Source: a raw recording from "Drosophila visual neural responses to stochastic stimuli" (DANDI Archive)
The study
The authors alter ion channel expression in single cell types of the fly's motion-detection circuit and ask how the timing of excitatory and inhibitory inputs sets the speed tuning of direction-selective T4 and T5 cells. Mi1 neurons of the medulla are an excitatory input to T4.

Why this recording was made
It is one of many in a collection that images identified neuron types with and without channel manipulations while flies view visual stimuli; it was not chosen for what it shows and may be uneventful. This living female expresses the bacterial sodium channel NaChBac in Mi1; other files show Mi1 with the potassium channel slowpoke. One greyscale panel shows GCaMP6f in Mi1 axons in the optic lobe (brighter when calcium rises; 930 nm excitation). The clip is an excerpt (raw frames 1449-2228 of 11577), four raw frames averaged per movie frame, about 0.31 s apart, 0 to 59.69 s, assuming 13 Hz (a header says 3 Hz, taken as an error). Averaging hides faster changes. The stimulus during the clip is not stored, and scale is not recorded. Fixed contrast, 1 px smoothing, enlarged 2x; apparently already motion-corrected, so black margins and jumps may be artefacts; horizontal stripes or uniform flicker are probably stray stimulus light. Bleaching is not corrected.

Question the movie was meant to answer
Does the fluorescence of Mi1 axons change over time in this fly, and if so where, when and how quickly?

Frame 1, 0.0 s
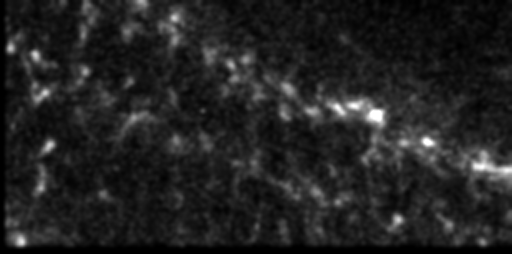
Mi1 is a columnar medulla neuron, with about one cell for each point in visual space. From other work, its main input L1 is glutamatergic and inhibits it, so light increments release Mi1 from inhibition, calcium enters its axon terminals, and acetylcholine is released onto T4 dendrites in layer M10. The inversion is not made at that synapse alone: ON responses need the glutamate-gated chloride channel GluCl-alpha across the circuit and also GABA receptors, yet Mi1-type neurons tolerate losing GluCl-alpha in themselves (PMC6845231). T4 compares Mi1 excitation with offset inputs, some inhibitory, so the timing of Mi1 output helps set which speeds T4 prefers. Here Mi1 also carries NaChBac, a slowly inactivating sodium channel that commonly gives plateau-like depolarizations longer than 100 ms but lowered excitability in Kenyon cells (PMC12487611), so its effect on Mi1 cannot be assumed.

At this moment GCaMP6f picks out a chain of compact varicosities running obliquely across the neuropil, with a fainter, more broken row below it and thin processes between. The chain is probably one medulla layer where neighbouring Mi1 arbors swell side by side, though the layer cannot be named from this view. A few varicosities far outshine the rest, which could mean higher calcium, more indicator, or simply better alignment with the focal plane. One frame cannot separate these, so it serves as a baseline: cells that are active should brighten and dim in place, while differences in expression should persist.

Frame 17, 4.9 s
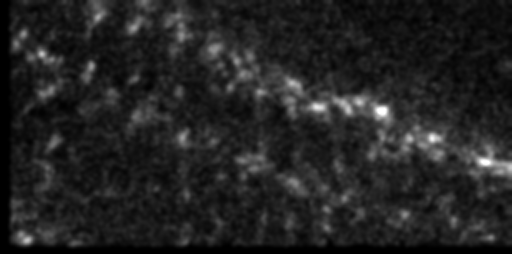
The Mi1 axons stay close to rest for four seconds and then probably show a weak coordinated calcium rise. From about 4.0 s the mid-chain varicosities and the fainter row beneath them brighten together, by roughly a quarter at 4.6 to 4.9 s, more than the weak sharpening of the rest of the field accounts for. The tissue has shifted slightly by then and small processes change shape, the arched neurite becoming a diffuse patch, so movement through the focal plane could still contribute to so small a change.

The varicosity that was brightest at the start stays brightest, though it and its neighbour have lost about a fifth of their signal by 4.9 s. Its lead is a lasting one, which fits more indicator, good focal alignment or sustained raised calcium, and argues against a brief response caught by chance. The distant end of the chain dims only slightly. Because the bend loses signal while the mid-chain and lower row gain, neither bleaching nor stray light would explain both. Whether NaChBac or a visual stimulus drives the weak rise cannot be judged here.

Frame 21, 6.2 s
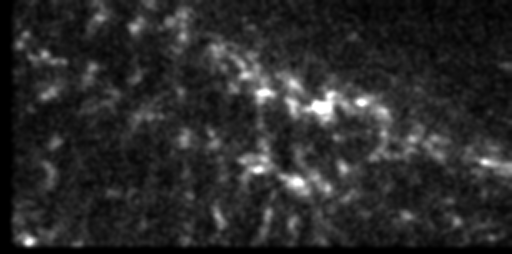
Several neighbouring Mi1 columns now undergo a strong calcium rise, far larger than the weak one around 4.6 s, which has faded by 5.5 s. At 5.8 s varicosities in the middle of the chain and boutons in the fainter row beneath them brighten in the same frame, and by 6.2 s one mid-chain varicosity and several lower-row boutons are about twice as bright as before. The thin processes between and below the rows also become clearer. Mi1 axons cross several medulla layers, so depolarization spreading along them would open calcium channels in both sets of varicosities, and at 0.3 s per view neither row leads.

The rise is local: the far ends of the chain change little, so stray light or uniform flicker is unlikely. Movement still contributes, since the tissue shifts slightly and a previously bright varicosity beside the active group dims. A light increment over these columns could be the trigger, as could NaChBac-supported spontaneous depolarization; without the stimulus record, these cannot be separated.

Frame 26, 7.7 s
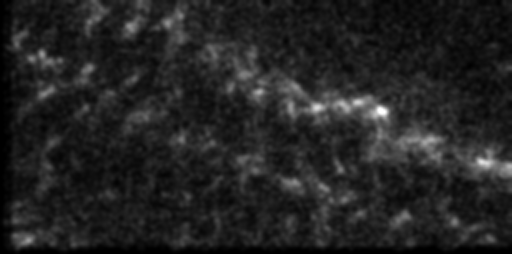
The Mi1 calcium rise peaks at 6.5 s and then collapses, completing a transient of roughly 1.5 s. Varicosities in both rows reach their maximum in the same frame, at about two and a half times their resting brightness or more, along with the thin processes joining the rows and those below them, as expected if depolarization invades whole axons across several columns. The varicosities keep their shape and place as they brighten and fade, so calcium explains the event much better than movement.

Most of the signal is lost between 6.5 and 7.1 s, as calcium is presumably buffered and pumped out; GCaMP6f's own decay sets part of this pace. The lower row falls close to background by 7.4 s, while the upper chain keeps a glow, probably from higher resting calcium or more indicator. The varicosity at the chain's bend stays bright, so it did not follow its neighbours' decline, although the process below it rose and fell with the group. By 7.7 s the tissue shifts and blurs, making the last dimming less certain. NaChBac could have prolonged the depolarization, but a visual response remains equally possible.

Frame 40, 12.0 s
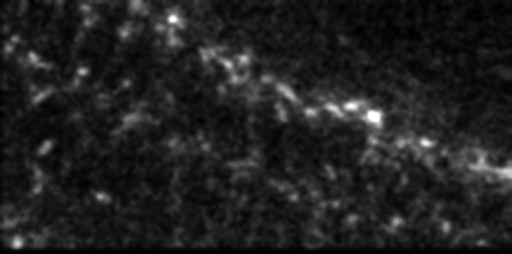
The Mi1 axons stay near baseline after their transient, with no second coordinated rise across the two rows in these four seconds. The columns that fired together at 6.5 s therefore do not reactivate at once, nor do they hold a plateau. If NaChBac supports regenerative depolarizations here, they are not repeating at short intervals, though an absent stimulus would look the same.

The varicosities of the lower row, still faintly visible at 7.7 s, become weaker and more broken by about 10 s. This could be the last calcium clearance, but slight movement out of focus is as likely. The varicosity at the chain's bend remains the brightest and looks stronger at 11.4 and 12.0 s. Much of the upper chain sharpens with it, and distant boutons become compact as the tissue shifts, so better focal alignment probably explains most of this gain. A small local calcium rise at the bend cannot be excluded.

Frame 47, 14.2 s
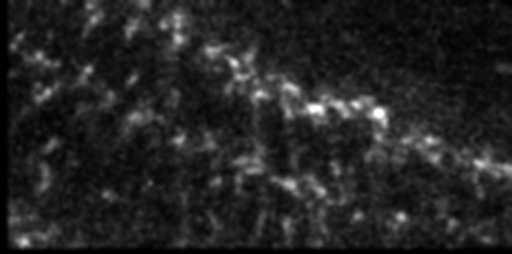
A small coordinated calcium rise appears in the Mi1 axons at 14.2 s, about eight seconds after the first strong one and in much the same mid-chain columns. From 12.0 to 13.8 s these columns stay quiet, and much of the chain softens and dims slightly, probably through a small focal drift. Then, within one frame, a mid-chain varicosity flares, boutons in the lower row brighten beneath it by about half, and thin processes between and below the rows become clearer. Both rows rise together, so neither leads at this time resolution, as expected if depolarization invades whole axons. The gain is only about a quarter to a third of that at 6.5 s.

The bend varicosity brightens much less than the mid-chain, which fits its brightness being mostly a standing property. Focus also sharpens across the field and the tissue has shifted, but the mid-chain and lower row gain far more than the chain's far end, so focus explains only part of the change. Recurrence would fit a repeated stimulus or intermittent NaChBac-supported depolarization. With only the onset visible, its course and full size are unknown.

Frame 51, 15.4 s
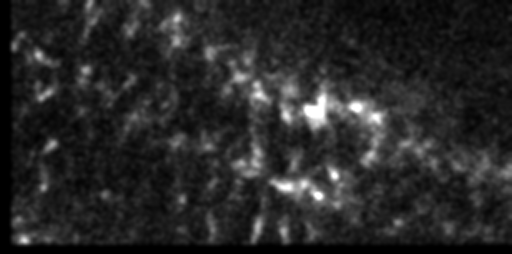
A second strong calcium rise now runs through the mid-chain Mi1 columns, starting between 14.8 and 15.1 s. The small rise at 14.2 s had faded within about 0.3 s, and at 14.8 s both rows were only slightly above rest, so the two are separate, with a weak rise preceding the strong one.

By 15.1 s, one frame later, the mid-chain varicosity flares beyond the display range, and lower-row boutons and the thin processes between and below the rows brighten with it. All remain raised at 15.4 s, when the lower row is still gaining slightly, as expected if depolarization again invades whole axons. The bend varicosity gains little and the far chain fades, arguing against stray light or uniformly better focus.

The boutons nearest the bend gain about one and a half times their resting signal, while the column farther away gains less than once. In the first event both sides rose about equally, so the weighting across columns has changed, either because a stimulus falls differently on them or because the focal plane has tilted. The onset is steeper than the first, which built over about three frames. Recurrence after nearly nine seconds fits either a repeated stimulus or intermittent NaChBac-supported depolarization; the decay is still to come.

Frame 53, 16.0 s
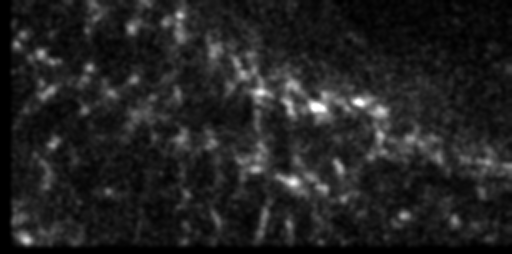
The Mi1 axons hold their second calcium rise close to its peak from 15.1 to 15.7 s and only then begin to clear it, so it is a genuine transient like the first but with a broader top. The mid-chain varicosity still exceeds the display range at 15.7 s, then contracts to a small bright core by 16.0 s. The main lower-row boutons, which are not clipped, also stay at their maximum through 15.7 s, while the one nearest the bend is already falling; by 16.0 s the row has lost nearly half its gain and the thin processes fade too.

Several distant boutons sharpen at 16.0 s as the tissue shifts slightly, so a general loss of focus cannot explain the dimming. The varicosity at the bend is weaker in this view and its neighbour is the brighter of the two, so a local focal change adds to the picture there.

The first event spent a single view at its peak. A top lasting at least 0.6 s suggests that depolarization, or its drive, went on longer this time. NaChBac is slow to inactivate and could help, but a longer stimulus would do the same, and the trigger remains unknown.

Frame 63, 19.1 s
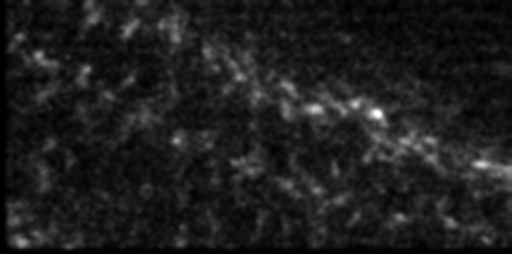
The Mi1 axons finish clearing calcium from their second transient, and no new coordinated rise follows. The mid-chain varicosity is still bright at 16.6 s, falls clearly through 16.9 s and levels off by about 17.5 s. The lower-row boutons fade over the same period, as do the thin processes beneath them. The steep initial fall therefore has a slower tail, and the whole event lasts about 2.5 s, longer than the first. Because its peak was no larger than the first, a longer drive or NaChBac-prolonged depolarization explains this better than a bigger calcium load; slow unbinding from GCaMP6f could add to the tail.

The bend varicosity does not hold steady: it is weaker than its neighbour at 16.0 s, stronger at 16.9 s, and nearly matched by it at 17.5 s. Slight focal movement probably causes this exchange. Blur at 18.5 s and a tissue shift by 19.1 s make the last dimming unreliable as a measure of calcium.

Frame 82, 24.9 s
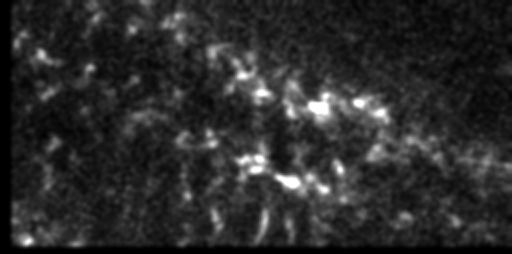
The Mi1 axons fire a third strong coordinated calcium rise, after about five quiet seconds in which both rows only sharpen and blur with small tissue movements. At 24.0 s the lower row is still faint and at 24.6 s it has barely begun to gain; by 24.9 s the mid-chain varicosity and several lower-row boutons exceed the display range. The thin processes below stand out as separate strands, probably axons of neighbouring columns, consistent with depolarization invading whole axons again.

Varicosities on the chain's side away from the bend brighten too, as they did in the first event, so the same block of columns is active rather than a broader one; the weighting toward the bend seen in the second event is gone. The bend varicosity gains about a quarter from one view to the next, against a doubling or more in the active group, and the far chain changes little. The change is therefore not stray light, and focus alone would not explain the lower row's gain, since it stayed faint in sharp frames at 22.2 and 24.0 s.

The three strong onsets are nine to ten seconds apart. In other Mi1 flies of this collection, including ones with slowpoke instead of NaChBac, fluorescence also rises about every ten seconds, which favours a repeating stimulus over a rhythm made by NaChBac.

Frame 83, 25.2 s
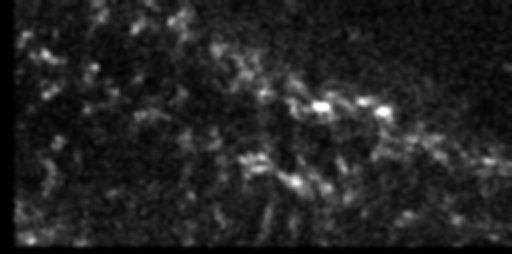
The Mi1 axons are already past the peak of their third calcium rise. Within one frame the lower-row boutons drop from saturated to moderate brightness, the thin processes below them fade, and the mid-chain varicosity shrinks to a smaller core that still exceeds the display range. Both rows lose roughly half of their gain in this one step, allowing for clipping, so calcium removal is not obviously quicker in either.

Varicosities on the side away from the bend dim even more completely, in step with the group, as expected if they belong to the same active columns. The bend varicosity holds its brightness while the active columns fall, so uniform loss of focus or stray light cannot explain the decline; a slight tissue shift could still exaggerate it.

A drop this fast is plausible for GCaMP6f as calcium entry subsides and calcium is buffered and pumped out. There is no broad top like that of the second event, so NaChBac gives no sign of holding a long plateau here, but the tail is still to come.

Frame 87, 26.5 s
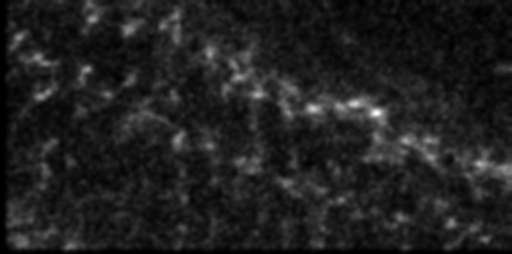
The Mi1 axons complete their third calcium transient, falling quickly at first and then along a slower tail. The mid-chain varicosity loses its saturated core by 25.5 s, dims more gradually through 26.2 s and then levels off, ending below the varicosity at the bend. The lower-row boutons and the thin processes beneath them also drop most by 25.5 s; one bouton remains distinct at 25.8 s, then sinks close to background.

Blur at 26.2 s exaggerates part of this loss, but by 26.5 s the bend varicosity and arched neurite are clearer again while the lower row stays faint. Calcium removal therefore explains the decline better than focus alone.

The event lasts under two seconds from onset to the end of its tail and is above half its height for only about 0.5 s, less than half as long as the second one, so the same axons do not give transients of fixed length. That variability is easier to explain by drive that differs from one event to the next than by a stereotyped NaChBac potential, although without a control fly this cannot show whether the channel lengthens them.

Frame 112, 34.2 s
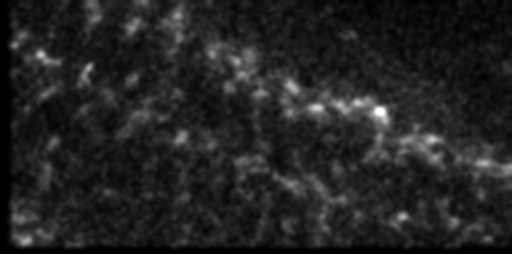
The Mi1 axons fire again after only a short pause: a brief coordinated calcium rise peaks at 28.6 s, less than four seconds after the third strong event. A weaker rise at 27.7 s precedes it. At 28.6 s the mid-chain varicosity exceeds the display range, varicosities away from the bend brighten, and lower-row boutons gain 50 to 100% together with the strands beneath them. The field is sharp in that view and the bend varicosity and far chain barely change, so focus does not explain it. At 28.9 s the tissue blurs while calcium is still raised, and by 29.2 s both rows are back near rest, so the peak is about half as high as the third event's and just as brief.

From 29.2 to 33.8 s the columns are quiet, with small exchanges between the bend varicosity and its neighbours that point to slight changes in focal plane. At 34.2 s the lower row regains thin, elongated profiles and the mid-chain varicosity brightens slightly, together with a sharper field; this may be a weak new rise. The two unequal events close together, followed by silence, do not look like a single regular discharge. They suggest a bout of varying drive, although NaChBac-supported firing in clusters remains possible.

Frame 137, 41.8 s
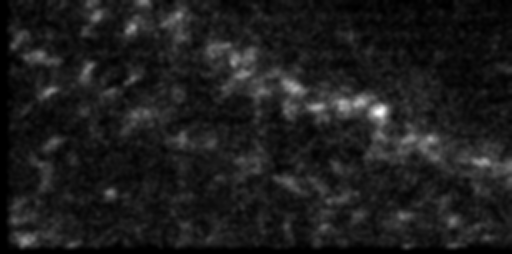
The Mi1 axons go through another strong coordinated calcium rise, which builds slowly. After a weak rise at 34.2 to 34.5 s, both rows climb from 35.1 s over about a second and peak at 36.0 s. The mid-chain varicosity exceeds the display range, while lower-row boutons and the thin processes below them brighten too, again as if depolarization invades whole axons. The bend varicosity gains nothing, so a general gain in focus does not explain it.

The columns away from the bend now gain about as much as the mid-chain, while the lower-row boutons nearest the bend gain much less, the opposite of the weighting in the second event. Either the drive reaches a different part of the group, as a changing visual stimulus could do, or the focal plane favours that side.

Most of the rise has gone by 36.6 s, and by 38.2 s the columns are near baseline, staying quiet to 41.8 s apart from slight wavering. In the lower row the peak is lower than in the third event but lasts longer. Its first weak onset comes about ten seconds after that of the third event, a spacing that fits the ten-second cycle seen in other Mi1 flies of this collection and so a repeating stimulus, with NaChBac perhaps shaping the size and length of each response.

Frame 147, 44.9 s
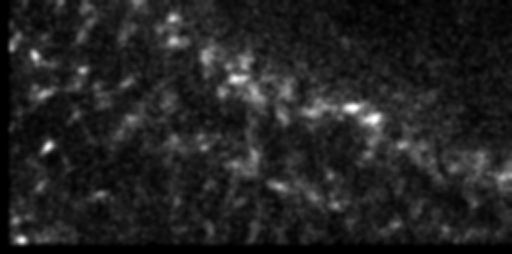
The Mi1 axons stay near baseline until 44.3 s, then begin another coordinated calcium rise at 44.6 s. The lower-row boutons, faint and broken until then, brighten by 40 to 80% in one view. So do a varicosity in the upper chain on the side away from the bend, the process descending from it and a thin strand below the lower row, while the mid-chain varicosity gains only slightly. Simultaneous gain along one column and in its neighbours again fits depolarization invading whole axons, here weighted away from the bend. By 44.9 s the lower row has lost nearly half of this gain in a blurred view, while the varicosity away from the bend stays bright.

The varicosity next to the bend behaves differently: it strengthens gradually between 42.8 and 44.0 s while the lower row stays dim, so this is probably a slow focal drift or a local change. The rise comes about ten seconds after the weak onset at 34.2 s, so the columns keep the same spacing. As at 14.2 s, a weak rise of this kind may precede a stronger one. The timing fits a repeated stimulus, but NaChBac-supported firing is not excluded.

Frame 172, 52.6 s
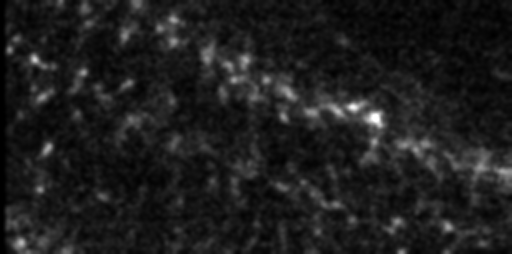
The Mi1 axons fire a second and larger calcium rise in this bout, peaking at 46.8 s, about two seconds after the weak one at 44.6 s. After the first fades to near rest by 46.2 s, both rows climb from 46.5 s: the mid-chain varicosity again exceeds the display range, the varicosity away from the bend doubles, and the lower-row boutons gain 40 to 85%. The descending process and the strands beneath the row brighten too, as expected if depolarization invades whole axons. The bend varicosity gains nothing and the view is as sharp as its neighbours, so focus does not explain the event.

Both rows decline by 47.1 s, leave a shoulder to 47.7 s and are back near rest by 48.3 s. The columns away from the bend again respond more strongly than the lower-row boutons nearest it. From 48 to 52.6 s the columns are quiet, so NaChBac is not holding them in a sustained high-calcium state.

The bend varicosity and its neighbour stay bright throughout, with slow changes that movement through the focal plane or standing differences in indicator explain better than axon-wide depolarization. A weak rise followed by a strong one, then silence, repeats the pattern of earlier bouts and fits a stimulus that varies within each presentation, though it does not identify the trigger.

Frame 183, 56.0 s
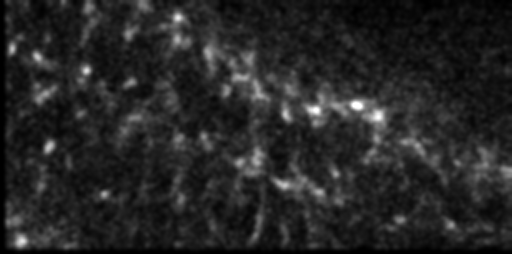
The Mi1 axons stay near baseline until about 55.1 s, then begin another modest coordinated calcium rise. The lower-row boutons regain some signal at 55.4 s, sink back at 55.7 s, and become clearly brighter by 56.0 s, gaining 50 to 80%. The upright process meeting that row and the thin strands beneath it strengthen too, as expected if depolarization invades whole axons of neighbouring columns. The mid-chain varicosity brightens by about half in the same view. The varicosity beside the bend instead climbs slowly from about 54 s, so slow focal drift probably contributes there.

The bend varicosity does not gain and the far chain stays dim and diffuse, which argues against stray light. The tissue does shift and the far side of the field becomes less sharp, so a tilt in focus could favour one region over another, but it would not make the lower row flicker on, off and on again within 0.6 s. The onset falls about eleven seconds after the one at 44.6 s, close to the spacing of the earlier bouts. The timing fits a repeating stimulus better than chance firing, without measuring what NaChBac adds.

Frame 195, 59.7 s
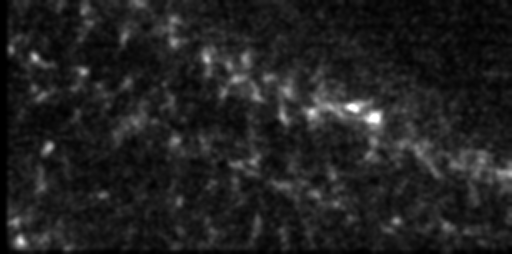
The Mi1 axons do not build the rise at 56.0 s into a strong transient, but calcium flickers repeatedly. Both rows stay raised at 56.3 s, weaken at 56.6 s, rise again at 57.2 to 57.5 s to about the same height, fade, and give a smaller rise at 58.8 s before the lower row falls to thin, faint profiles by 59.7 s. The second rise includes the varicosity beside the bend and, slightly, the bend itself, so better focus may contribute, but the lower row gains far more than the rest of the field. Several modest rises within three seconds fit drive that fluctuates while it lasts.

Over the minute, calcium in these axons rises strongly and locally six times, at 6.5, 15.4, 24.9, 28.6, 36.0 and 46.8 s, with weaker rises around 4.6, 14.2, 44.6, 56.0 and 57.2 s. All of them fall into six bouts beginning about every ten seconds, each lasting up to five seconds and separated by about five quiet ones. Later rises are smaller, which adaptation, focal drift or bleaching could explain. A repeating visual stimulus is the likeliest pacemaker, because other Mi1 flies of this collection cycle at the same interval with a different channel. NaChBac's own contribution cannot be established without control flies.

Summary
Mi1 neurons carry visual signals column by column to T4. From other work, light increments relieve inhibition from L1, so Mi1 depolarizes, calcium enters and acetylcholine is released. NaChBac could amplify or prolong that depolarization, although it lowers excitability in at least one fly cell type (PMC12487611).

In the GCaMP6f-labelled axons a group of mid-chain columns fired six clear calcium transients, peaking at 6.5, 15.1–15.7, 24.9, 28.6, 36.0 and 46.8 s. Weaker rises came near 4.6, 14.2, 44.6, 56.0 and 57.2 s. Varicosities in both rows and the thin processes between and below them brightened together, as expected if depolarization invades whole axons. All the rises fell into six bouts, starting about every ten seconds, lasting up to five seconds and separated by about five quiet ones. Signal in the lower row rose by roughly one to two times its resting level in the first three strong events and by less afterwards. The varicosity at the bend stayed bright with little gain in these events, so its brightness is probably lasting calcium, indicator level or focal alignment.

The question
Yes: Mi1 axon fluorescence changes, locally and repeatedly. Mid-chain varicosities, lower-row boutons and their thin processes respond, the far chain hardly does. Each strong rise takes from one view (0.3 s) to about one second, and stays above half its height for 0.5–1.3 s. Most of the fall then takes about 0.6 s, with a tail of up to two seconds. The clearest evidence is the 24.9 s frame against 24.0 s, and the 28.6 and 46.8 s frames against 30 and 50 s. Sharpness and brightness elsewhere in the field do not predict these gains, so focus is not the main cause. Four-frame averaging, clipping and indicator kinetics limit the speeds. The ten-second timing is most likely set by a repeating visual stimulus: the five other Mi1 recordings examined, two with NaChBac and three with slowpoke, also have their dominant period at 9.9–10.4 s, weakly in one. Without the stimulus record and unmanipulated flies, the movie cannot show what NaChBac adds.

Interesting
1. Activity comes in bouts, not single events. Each five-second window holds rises of different size and spacing, such as 24.9 then 28.6 s, or 44.6 then 46.8 s. A stimulus that fluctuates within each presentation would do this; NaChBac firing in clusters gated by the stimulus is an alternative. Confidence in the ten-second cycle is high, in its cause moderate. Recover the stimulus and align responses across repeats, and image in darkness.

2. The same columns recur, but their weighting changes. At 15.4 s the lower-row boutons nearest the bend gain about twice as much as those farther away; at 36.0 and 46.8 s the balance reverses. Different columns may see different parts of a changing pattern, or the focal plane may tilt; low to moderate confidence. Map receptive fields and add a calcium-insensitive second label.

3. Transients vary in length, and these responses are brief and local compared with some other flies. The second event holds its peak for at least 0.6 s, the third for one view. Two slowpoke flies and one NaChBac fly stay raised across most of each five-second window, over much more of the field. Channel expression, stimulus or imaging plane could differ; low confidence with so few flies. Compare matched stimuli in NaChBac, slowpoke and control flies.

4. The two rows rest differently. Lower-row boutons return almost to background, while the upper chain keeps a glow. Resting calcium, indicator content or extrusion could differ between compartments of one axon; low to moderate confidence, since focus also differs. Use a ratiometric indicator and volumetric imaging of single labelled Mi1 cells.

